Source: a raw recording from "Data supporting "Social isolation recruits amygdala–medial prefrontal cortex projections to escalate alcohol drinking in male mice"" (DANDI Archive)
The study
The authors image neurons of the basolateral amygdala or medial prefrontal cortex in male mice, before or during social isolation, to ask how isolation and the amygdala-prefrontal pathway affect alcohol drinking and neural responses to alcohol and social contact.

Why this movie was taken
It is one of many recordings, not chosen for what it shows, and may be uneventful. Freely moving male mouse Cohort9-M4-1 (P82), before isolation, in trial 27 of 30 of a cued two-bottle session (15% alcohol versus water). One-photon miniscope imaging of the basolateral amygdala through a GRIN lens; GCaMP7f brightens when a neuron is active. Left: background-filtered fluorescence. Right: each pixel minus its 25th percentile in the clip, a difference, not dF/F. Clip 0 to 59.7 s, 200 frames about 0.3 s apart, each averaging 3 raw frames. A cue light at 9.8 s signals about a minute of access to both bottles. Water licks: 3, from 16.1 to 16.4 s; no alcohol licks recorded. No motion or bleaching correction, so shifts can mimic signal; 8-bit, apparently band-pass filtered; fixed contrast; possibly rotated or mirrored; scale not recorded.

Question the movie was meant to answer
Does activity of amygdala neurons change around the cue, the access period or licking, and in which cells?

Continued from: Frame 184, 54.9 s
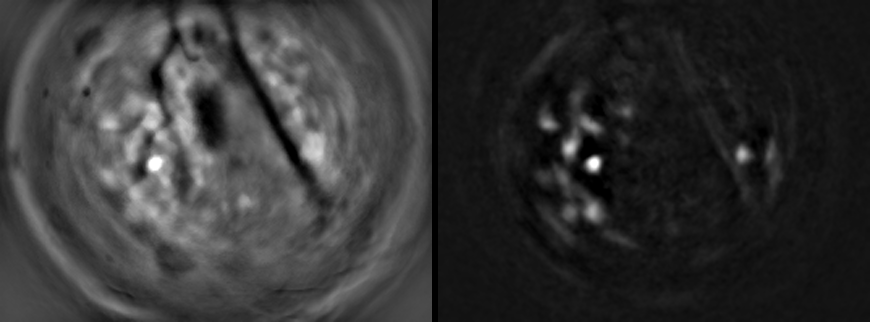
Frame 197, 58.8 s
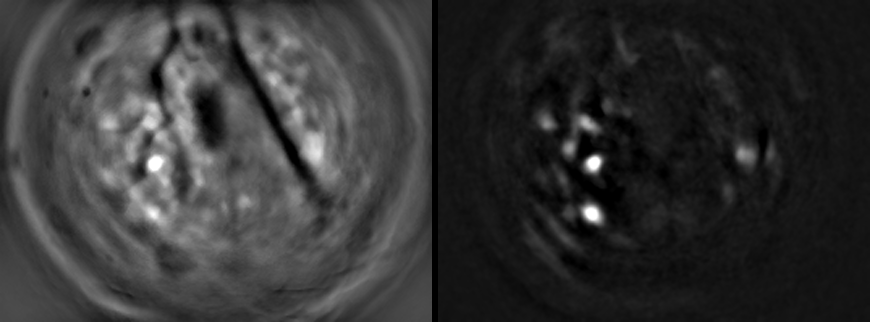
A neuron in the lower main cluster fires strongly, giving one of the cleanest single-cell events of the trial. Its soma, the round spot that began rising at about 53.5 s, climbs steadily to the display ceiling by about 57.6 s and also brightens in the filtered fluorescence. The tissue hardly moves meanwhile, so repeated spiking explains the climb. Its fainter companion does not follow and declines.

The upper cell that fired before the cue has a second strong event, rising from 54.6 s to a peak at about 56.4 s and then fading slowly. It climbs during the same seconds as the lower neuron, so the two may share input, though the lower one continues after the upper one has stopped rising.

The central neuron dims until about 56 to 57.5 s, then recovers by 58.8 s, another lull rather than an end to its firing. The neighbour just above it fades over the same seconds, as does the source across the vessel after its peak at about 55 s, as their calcium is cleared. The small tissue movement at 58.8 s is too slight to explain the central cell's recovery. With no licks recorded since 16.4 s, ongoing activity or behavioural state remains the likelier driver.

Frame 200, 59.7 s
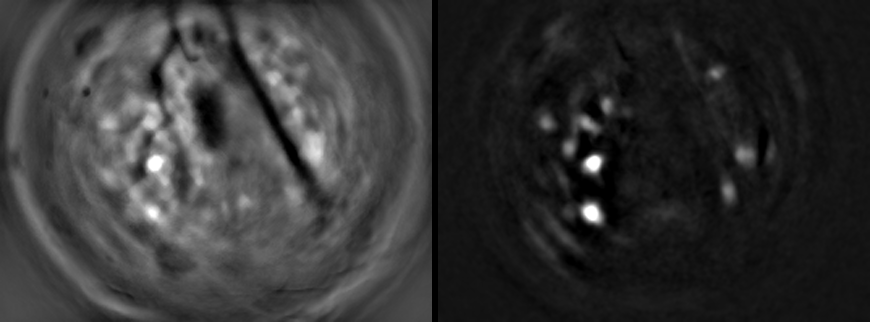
Two neurons in the main cluster, the central cell and the lower one, are still firing at the end of the clip. The lower soma is clipped at the display ceiling of the difference image but goes on brightening in the filtered fluorescence, and the central soma's unclipped rim also rises, so spikes are still adding calcium in both.

Three smaller sources come on together from about 58.5 s: one beside the vessel branch, one in the upper group across the long vessel, and one near that vessel's lower end, on the main-cluster side. Each climbs for four or five frames as a compact spot. A similar tissue displacement at 11 to 12 s produced no such rise at these places, so these are probably neurons firing. The last site had fired several times before. Their near-synchrony could reflect a shared input or chance. The curved capillary line turning dark at the same time is a change in blood, not neural activity.

Across this trial, the amygdala shows staggered activity in many cells, sometimes several within a second, with no clear network-wide response to cue, access or water licks. One trial cannot establish cue- or lick-tuned neurons, and without alcohol licks it cannot test responses to drinking alcohol.

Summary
The basolateral amygdala assigns value to cues and outcomes through principal neurons that, in other work, fire sparsely under local inhibition. Spiking admits calcium, which brightens GCaMP7f. Here most events rise over one to several seconds and fade over about 3 to 11 s, so a climb shows continuing spikes, but a fall cannot separate tapering from slow clearance.

Tissue shifts are at most about a tenth of a soma width, and single-cell events remain when they are removed. An upper neuron fires from 6.6 s, before the cue. Another, across the vessel, starts within a frame of the cue and climbs to 13.5 s. A lower outer neuron fires from 13.4 to 20.7 s, and a cell beside the vessel branch rises at the licks (16.5 s) and more strongly at 21.9 to 24 s. Several cells rise together near 35 s. A central neuron then stays raised to the end with lulls at 42.6 and 56 s, an outer neuron peaks at 45.3 s with several neighbours, and a lower neuron climbs from 53.5 s and is still rising at 59.7 s. Small groups sometimes start together, but the field is never recruited as a whole.

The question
The movie answers partly. Neuronal activity changes throughout, including before the cue and during access. Two cells have timing worth testing: one across the vessel that starts at 9.6 to 9.9 s, around the cue, and the branch-side cell that starts 0.1 to 0.4 s after the first lick. The latter fired more strongly 5 s later without licks. Neurons switch on about once per second across the field, so one start near any given event is expected by chance.

There is no burst of onsets at the cue; in other work about an eighth to a quarter of these cells respond to tones or water and most show only spontaneous activity (PMC6281657). The lower outer neuron begins nearly 3 s before the licks, so licking did not start it; approach might have. One trial, with three water licks and no alcohol licks, cannot establish tuning or test alcohol responses.

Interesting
1. Many strong events come 17 s or more after the last lick. This could reflect waiting, exploration or another behavioural state. Confidence is fairly high for the timing, low for the cause. Traces from all 30 trials, aligned to behaviour video, would test it.

2. The central neuron stays raised for about 24 s and re-brightens after each lull, so clearance of one burst cannot explain it. Recurrent excitation, lasting input or an interneuron's tonic firing could sustain it. Confidence is fairly high that spiking recurs, low about mechanism. Electrophysiology and cell-type labelling could separate these.

3. Some cells start together (four or five near 35 s, three near 44.5 s, three near 58.5 s). Shared input is possible, but the tightest clusters are not larger than expected from random onsets at this rate, so confidence is low. Shuffled correlations across trials would test it. Dark surrounds around bright cells come from spatial filtering, and round dark spots before an event are cells below their usual level; neither is evidence of inhibition.

4. The long vessel broadens by up to about a tenth near 9, 15.6 and 18.5 s with its centre in place, and a fine capillary loop flickers independently of movement. Dilation and red-cell flow are likely, a change of depth is possible. Confidence is moderate; a labelled plasma would test it.

